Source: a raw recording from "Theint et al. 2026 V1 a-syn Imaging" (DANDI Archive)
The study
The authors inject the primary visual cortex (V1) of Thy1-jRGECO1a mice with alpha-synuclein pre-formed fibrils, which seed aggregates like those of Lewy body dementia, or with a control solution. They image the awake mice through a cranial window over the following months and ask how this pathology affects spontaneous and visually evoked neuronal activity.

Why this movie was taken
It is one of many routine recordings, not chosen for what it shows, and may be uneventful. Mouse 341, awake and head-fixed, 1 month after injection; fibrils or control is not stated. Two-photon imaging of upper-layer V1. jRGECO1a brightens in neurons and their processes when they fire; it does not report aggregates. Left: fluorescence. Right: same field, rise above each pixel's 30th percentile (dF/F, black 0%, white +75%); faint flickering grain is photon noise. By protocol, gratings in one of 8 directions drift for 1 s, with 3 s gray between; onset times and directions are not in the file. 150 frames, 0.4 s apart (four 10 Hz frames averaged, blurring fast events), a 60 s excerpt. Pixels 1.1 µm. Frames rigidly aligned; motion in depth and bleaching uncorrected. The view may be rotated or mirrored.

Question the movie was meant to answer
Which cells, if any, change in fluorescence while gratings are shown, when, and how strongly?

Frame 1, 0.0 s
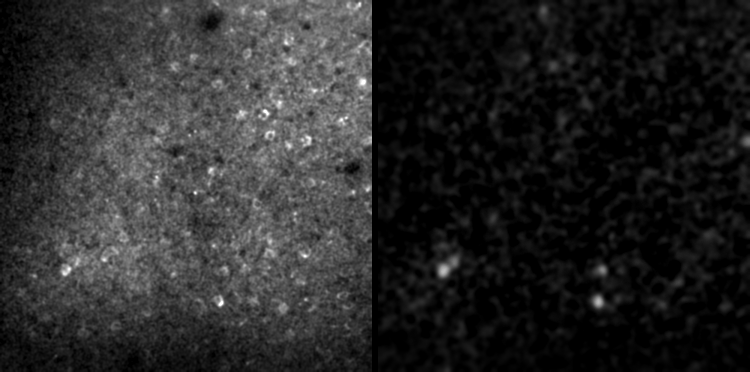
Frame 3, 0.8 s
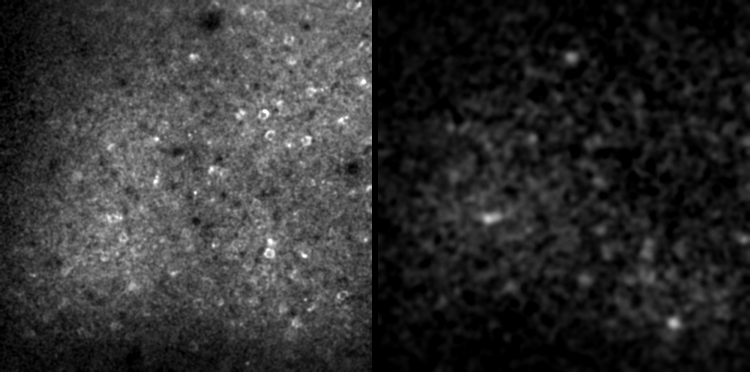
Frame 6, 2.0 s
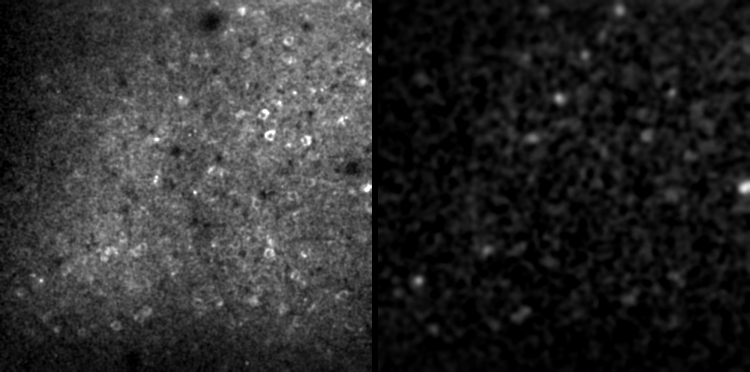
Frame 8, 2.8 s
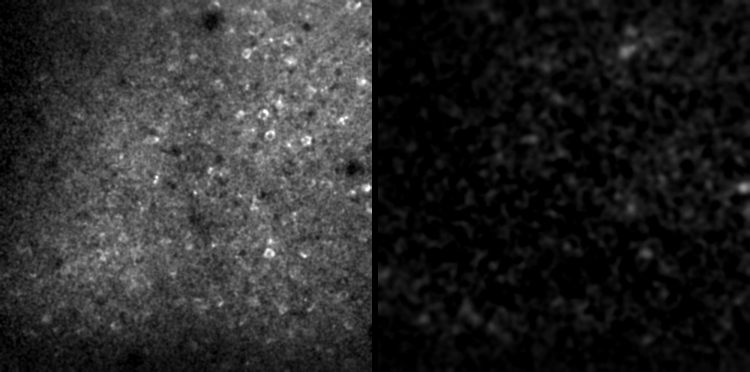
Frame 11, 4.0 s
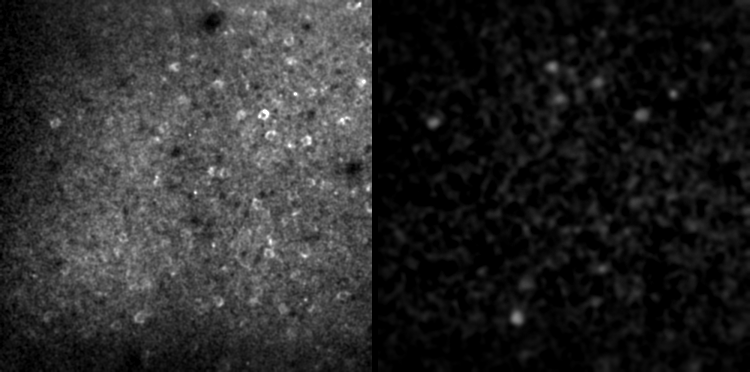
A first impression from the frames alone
A few neurons recur in late gray, just before the next expected response, and not during the shared responses. Seen in the displayed frames: the low-central soma is raised at 0.0, 8.4, 15.2 and 47.6 s, weakly at 11.6 and 27.2 s. The far-side soma is raised at 4.0, 8.4, 11.6, 44.0 and 47.6 s, and is probably the cell noted at 39.2 and 43.2 to 43.6 s. On the inferred 4 s cycle all these times fall at 3.2 to 0.4 s, ahead of the 0.8 to 1.6 s response window, and I see neither cell clearly raised in the displayed response-window frames. The far-side cell seems to fire on nearly consecutive cycles (4.0, 8.4, 11.6; then 39.2, 43.6, 47.6). Inference: 1.5 s or more after the probable grating end is late for an ordinary offset response, so these could be cells suppressed by gratings that recover in gray, cells favouring the gray screen, or cells anticipating a predictable onset. The cells were picked by eye among about 122 sources, and roughly 40% of displayed frames fall in this part of the cycle, so chance is a serious rival.

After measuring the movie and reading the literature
Two neurons firing between gratings, probably by chance
Two neurons in a mouse's visual cortex often fired in the gray pauses between moving stripes, but only 5 of 11 and 5 of 9 of their bursts fell just before the next expected response, about what chance gives, so nothing here shows that the cells expect the next stimulus.

The two cells are real, but their preference for late gray is not secure. Late gray, as the reader defined it, fills 40% of the 4 s cycle. It contains 5 of 11 event peaks of the low-central cell and 5 of 9 of the far-side cell, against 4.4 and 3.6 expected (p = 0.47 and 0.27). The shared-response frames contain 2 of 11 and 3 of 9, so neither cell avoids them demonstrably.

Both are ring-shaped somata that brighten in the raw panel and are found again in the same field a month later. The field mean follows a stable 4 s cycle with a shared response at clip phase 0.8-1.6 s. Grating onsets are not recorded, so what is seen is timing relative to that response; any cause is inferred.

Most of the reader's event times hold. The low cell, however, also fires in mid-gray, including its largest event at 14.4 s. Both cells peak at phase 0.8 s on some cycles, and the far cell fires in only two bouts.

Some evidence leans the other way. Weighted by amplitude, the far cell's late bias has p = 0.006-0.009 before correction, and it is present in both halves of the clip. Four or seven of 112 cells favour late gray at p<0.01, against about 0.9 expected (P = 0.036 or 0.007). No single cell passes a 10% false-discovery rate.

Elsewhere there is no clear repeat. In another mouse, windows clear of the response hold 0-2 cells, though a window touching its rising edge holds 5-10 of 134. In the same mouse at three months, windows before the response hold 0-1 of 119. One movie has locked cells but no field cycle and cannot be classified. In black-screen movies no cell passes correction, yet most active cells still show some chance clustering.

I therefore think this is ongoing bursty activity that often fell in the pauses, noticed by eye (65%). Both cells fire strongly before a black screen, so neither needs gratings or a rhythm. Mild suppression by gratings is the main alternative (20%), but neuropil subtraction creates much of that appearance. Anticipation (3%) lacks a significant ramp: p = 0.09 in each cell, and the far cell's activity falls before the response.

The preprint could not be opened. The nearest paper read, PMC10849505, already describes L2/3 cells ramping through gray before training, which did not change significantly with learning. Nothing secure is left as new. Logged onsets, the full recording and jittered or omitted gratings would be needed to go further.

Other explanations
1. Mild suppression by gratings with recovery in gray, about 20%. FOR: low cell has no peaks at 1.2-1.6 s; cells chosen as gray-preferring show in held-out cycles a broad gray elevation, 0.42, 0.48, 0.65, 0.55, 0.38 over phases 2.8-0.4 s at x0.5. AGAINST: with no subtraction only about 2.4 cells per split are chosen, against 4.8 at x0.5 and 17.8 at x1, so much of it is made by subtracting a responding neuropil; low cell still has 2 of 11 peaks in the response frames, where 3.3 are expected (p = 0.31).

2. Delayed off or rebound response, about 6%. FOR: held-out gray profile rises after the response. AGAINST: most far-cell gray peaks come 1.6 s or more after the shared response ends; published slow rebound was not evident for flashes above 200 ms.

3. Tuning to direction, or arousal/running bouts, about 6%. FOR: far-cell bouts about 35 s apart. Untested: neither variable is available.

4. Anticipation, about 3%. FOR: the far cell's strongest peaks are at 3.2-3.6 s. AGAINST: no significant ramp within gray (p = 0.09 in each cell, a trend), far profile falls 1.73, 1.57, 1.05, 0.66 over phases 3.2-0.4 s, many cycles empty, no clear repeat.

5. Processing artefact as sole cause: unlikely. See tried_and_rejected.

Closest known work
Nearest: PMC10849505 (opened passages; supplementary figure 7 described in text, not seen). Same: awake mouse V1 L2/3 two-photon imaging, gratings separated by gray, a population ramping up to the end of gray; it 'looks like' anticipation but was present at baseline, including early trials, and did not change significantly with training. Differs: 0.8 s gray, 1 s sequences, many trials, known onsets; here 3 s gray, 15 cycles, inferred timing. Left as new: nothing secure.

PMC4537103 (opened passages). Late V1 activity 0.4-2 s after 17-50 ms grating flashes in awake mice; LFP rebound not evident above 200 ms.

PMC6181368 (opened passages). Thy1-jRGECO1a half-decay about 110-180 ms in V1 (anesthetized), so slow indicator decay is an unlikely cause.

PMC7591255 (abstract only). V1 VIP cells suppressed by many directions and contrasts; different cell type.

PMC8643497 (opened passage). Alpha-synuclein seeding, whisking epochs; no grating test in the passage returned.

PMC7237886 (opened passages). Repeated gratings with gray gaps; returned passages do not address late-gray cells.

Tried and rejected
- Could processing have produced it? Averaging four frames (0.4 s bins, exactly 10 per 4 s) blurs phase by up to a bin, so 'late gray' and 'onset' cannot be separated at phase 0.4-0.8 s. The 60 s excerpt of 150 s leaves 15 cycles and is the main weakness. The 30th-percentile dF/F baseline alters display contrast, but measurements used the fluorescence panel. No projection is involved. Residual motion in depth is untested. Neuropil subtraction inflates gray preference, but the far-cell shift test survives without it (p = 0.011, 0.009).
- Continuous-trace counts at x1 (45 of 112 locked at p<0.01) were not used as evidence for late-gray cells.
- Positive control: unsubtracted events-only windows at the shared response give 26-28 of 112 cells at p<0.01.
- Placing onsets from raw-frame numbers and protocol: response phases did not line up across movies to better than about 0.5 s; not used.
- Registration to rec_16235952 and rec_16236010 failed (r below 0.1); to rec_16235951 succeeded (r = 0.63).
- Low and far cells do not co-fire (r = 0.04).
- A script failed on rec_16236010's held-out profile; no result taken.
- My first draft favoured gray preference at 55%; peak counts came out against it and I lowered it.

